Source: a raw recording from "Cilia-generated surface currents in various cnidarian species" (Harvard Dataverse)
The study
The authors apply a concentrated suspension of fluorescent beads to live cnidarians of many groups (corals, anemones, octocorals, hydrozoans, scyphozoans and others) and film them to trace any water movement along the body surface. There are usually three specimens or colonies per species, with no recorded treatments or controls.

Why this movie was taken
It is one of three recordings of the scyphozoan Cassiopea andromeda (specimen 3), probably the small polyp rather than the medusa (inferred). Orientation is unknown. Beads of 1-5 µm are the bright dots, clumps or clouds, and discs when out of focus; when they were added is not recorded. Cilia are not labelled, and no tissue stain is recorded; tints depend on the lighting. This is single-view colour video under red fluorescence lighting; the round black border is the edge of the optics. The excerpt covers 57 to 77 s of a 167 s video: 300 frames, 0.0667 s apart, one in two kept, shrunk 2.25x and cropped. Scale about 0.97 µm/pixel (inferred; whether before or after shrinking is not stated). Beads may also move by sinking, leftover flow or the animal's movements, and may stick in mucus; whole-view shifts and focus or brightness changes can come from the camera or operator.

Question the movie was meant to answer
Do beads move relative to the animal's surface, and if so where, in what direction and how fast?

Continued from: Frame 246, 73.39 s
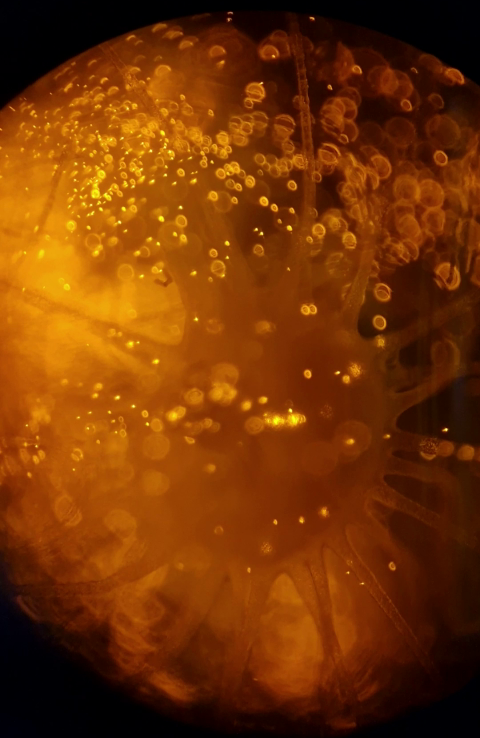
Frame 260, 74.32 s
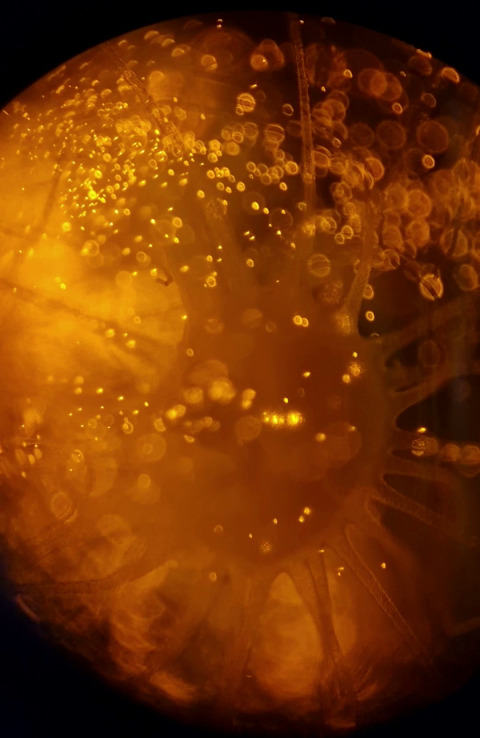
The polyp keeps driving fast water over its disc while slower water passes the rim, probably behind it. A bead at a tentacle base rounds the tentacle, sharpens, hesitates, then runs inward at about 60 µm/s (140 if the scale applies to the unshrunk video). This repeated acceleration again fits a layer driven by epidermal cilia. Ahead of it, a bead follows the same route at about 30-35, and small beads enter from another part of the rim at about 25-35.

A large blurred disc instead slides past a tentacle and becomes speckled as it overlaps the body margin. It is probably seen through tissue, so some slow approach toward the disc may be background drift behind the polyp, not feeding inflow.

The close bead pair edges toward the disc, then nearly stalls. Its tilt reverses and its spacing changes, so its beads are not rigidly joined; separate depths or a flexible mucus tether fit better. Near the other margin, the circling bead turns back from the rim once more and comes up beside a fixed neighbour, sharp rather than speckled. No tentacle shortens, and no bead visibly enters a mouth.

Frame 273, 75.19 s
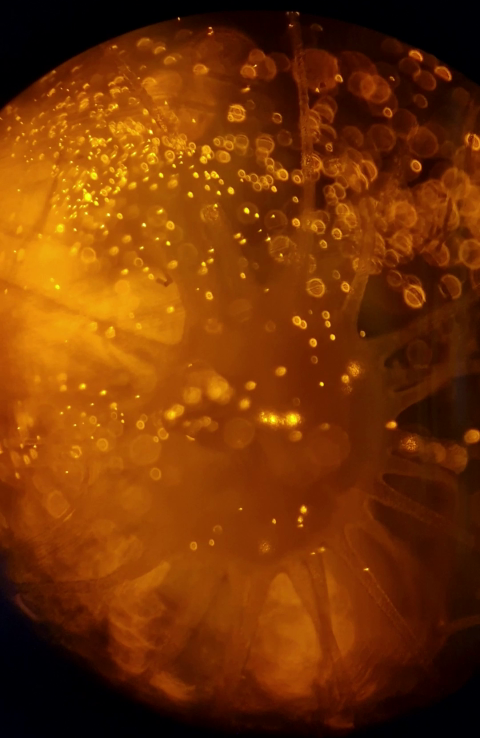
The polyp delivers a burst of beads through one tentacle base, probably because a patch of bead-rich water has reached the steady stream there, not because its cilia beat faster. A bright speckled patch at the base clears as several separate beads emerge around it and run onto the disc, the leaders at roughly 70-80 µm/s (about 160-180 if the scale applies to the unshrunk video). The patch was therefore mostly passing beads seen through tissue, not stuck material. On the far side of the same tentacle, a bead follows at only about 28 µm/s, fitting acceleration as water enters the ciliary layer.

The close bead pair stays nearly stalled as the others pass, so it is probably tethered or in slower water. Near another margin, the bead that had circled since the start of the excerpt has stopped, sharp, beside a fixed neighbour: after several loops it appears to have been caught. Elsewhere, beads enter between tentacles at about 35 µm/s and past the fixed margin cluster at about 50, while others slide beyond the central clump at about 40. No tentacle shortens, and no bead visibly enters a mouth.

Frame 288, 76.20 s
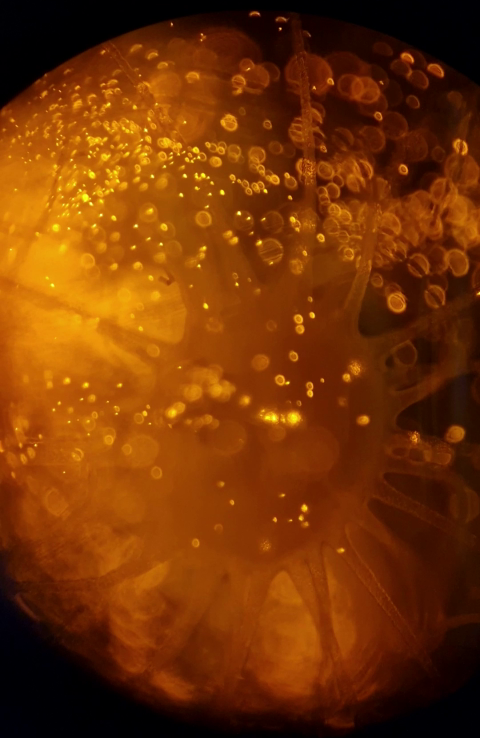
The polyp carries its burst of beads across the disc and turns the leaders short of the fixed central clump, sliding them sideways at about 30-35 µm/s (70-80 if the scale applies to the unshrunk video). Behind them, a close doublet runs inward at about 60 µm/s (135 unshrunk) with its spacing almost unchanged. Its beads either are joined or share one layer of the stream, probably close to the driving cilia. The stalled pair upstream barely advances, but its beads line up with the flow and move apart, which fits a stretching mucus tether or slightly different depths.

Facing the clump, the looping speckled bead comes out to the rim, sharpens and turns inward for the third time, about 5 s after its last turn, so that circulation persists. The bead near the other margin, which used to circle, stays where it stopped.

At the tentacle bases, a large disc moves outward at about 25-30 µm/s and becomes speckled as tissue overlaps it, while a sharp bead enters beside it at about 45. The outward flow there probably passes behind the polyp. Inflow continues from two other sectors at about 30-40, no tentacle shortens, and no bead visibly enters a mouth.

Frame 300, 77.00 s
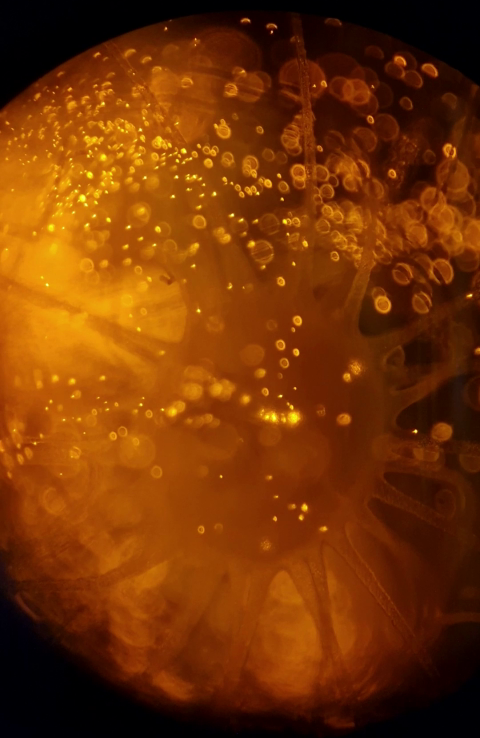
The polyp releases one bead of the stalled pair into its stream while holding the other, so the two behave independently. The downstream bead moves off at about 50 µm/s (115 if the scale applies to the unshrunk video), then slows as it turns sideways. Its partner barely shifts, even as a third bead sweeps past at about 50. Mucus probably still holds the partner, and the departing bead either broke a tether or slipped into a faster layer driven by epidermal cilia.

Ahead, earlier arrivals slow to about 20-35 µm/s short of the fixed central clump, as expected where opposing streams meet and turn toward the exit side. From the opposite margin, beads still run inward at about 30-35 and pass the bead that stopped circling, which stays put. Out-of-focus beads beyond the rim share a slower drift of about 15-20, partly leftover flow.

By the end of this excerpt, transport relative to the surface is clear: water comes in over most of the rim and much of it leaves over one side. Whether any is diverted into the mouth is not shown; no tentacle shortens, and no bead visibly enters.

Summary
The polyp, probably a scyphistoma seen roughly face-on, keeps its tentacles extended while moving water across its oral disc, most likely with epidermal cilia. From 57.0 to 77.0 s, beads enter past tentacle bases and between tentacles over most of the rim, typically at 30-75 µm/s and at most about 85. The streams meet near the bright central clump, turn sideways, often blur (59.5, 63.9, 72.4, 76.2 s), and much of the water leaves together over one side of the margin at 25-45 µm/s, slowing to about 10 among the tentacles. Beads also come in beside that exit, and one turns back toward the rim at 68.9 s, so flow differs with depth. Background drift outside is 10-20 µm/s. Beads slide along the clump without being caught (60.7, 66.8, 73.4 s). Beneath the tissue near the rim, two speckled beads circle repeatedly; one stops at about 74.3 s. A burst of beads at 75.2 s follows an existing route, so it probably reflects bead supply, not faster cilia. Attached beads shift only about 15 µm in 20 s, together with much of the body, which drifts or leans slowly. No tentacle shortens and no bead visibly enters a mouth.

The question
Largely answered. Beads clearly move relative to the surface: they cross the rim inward from opposite sides while attached beads barely shift, then converge and leave over one side. Inflow from opposite margins, and at 71.5 s movement against the background drift, rule out a uniform current or sinking as the sole cause. Leftover drift runs toward the exit, however, so it or a tilt of the body may set which side the water leaves. Speeds over the disc are mostly 30-75 µm/s, up to about 85 (roughly 70-170, up to 190, if the scale applies to the unshrunk video). Height above the epidermis and any share entering the mouth remain unresolved. Cilia are inferred, since none are visible and there is no control without beating.

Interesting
First, two speckled beads follow closed paths inside the body outline. One, facing the clump, sharpens at the rim and turns inward at 64.8, 70.8 and 75.8 s. The other, near another margin, turns back from the rim at about 57.9, 60.1, 65.3, 70.1 and 74.1 s, then stops. They may be swallowed beads carried round the gastrovascular cavity by gastrodermal cilia; cilia drive two-way flow there in black corals [PMC13319206]. The looping is certain, the place a guess, since an eddy behind the body could look similar. Optical sections, or dye kept to the cavity, would decide.

Second, inflow over most of the rim leaves as one stream on one side. If the disc is tilted, this could be a jet rising from the mouth region, which would carry used water away from the incoming water. The route is fairly certain, the jet is a guess. In another specimen, apparently seen from the side, beads run along the body to the tentacle crown and then away from it, which fits. Rotating the polyp in still water, with and without ciliary arrest, would test it.

Third, a bead held at a tentacle base for over 15 s is joined by another at about 73 s, both shift, and one departs at 76.5 s. Mucus may hold particles temporarily and yield when load is added. Confidence is low, because depth could explain it. Lectin-stained mucus and beads with different coatings would test this.

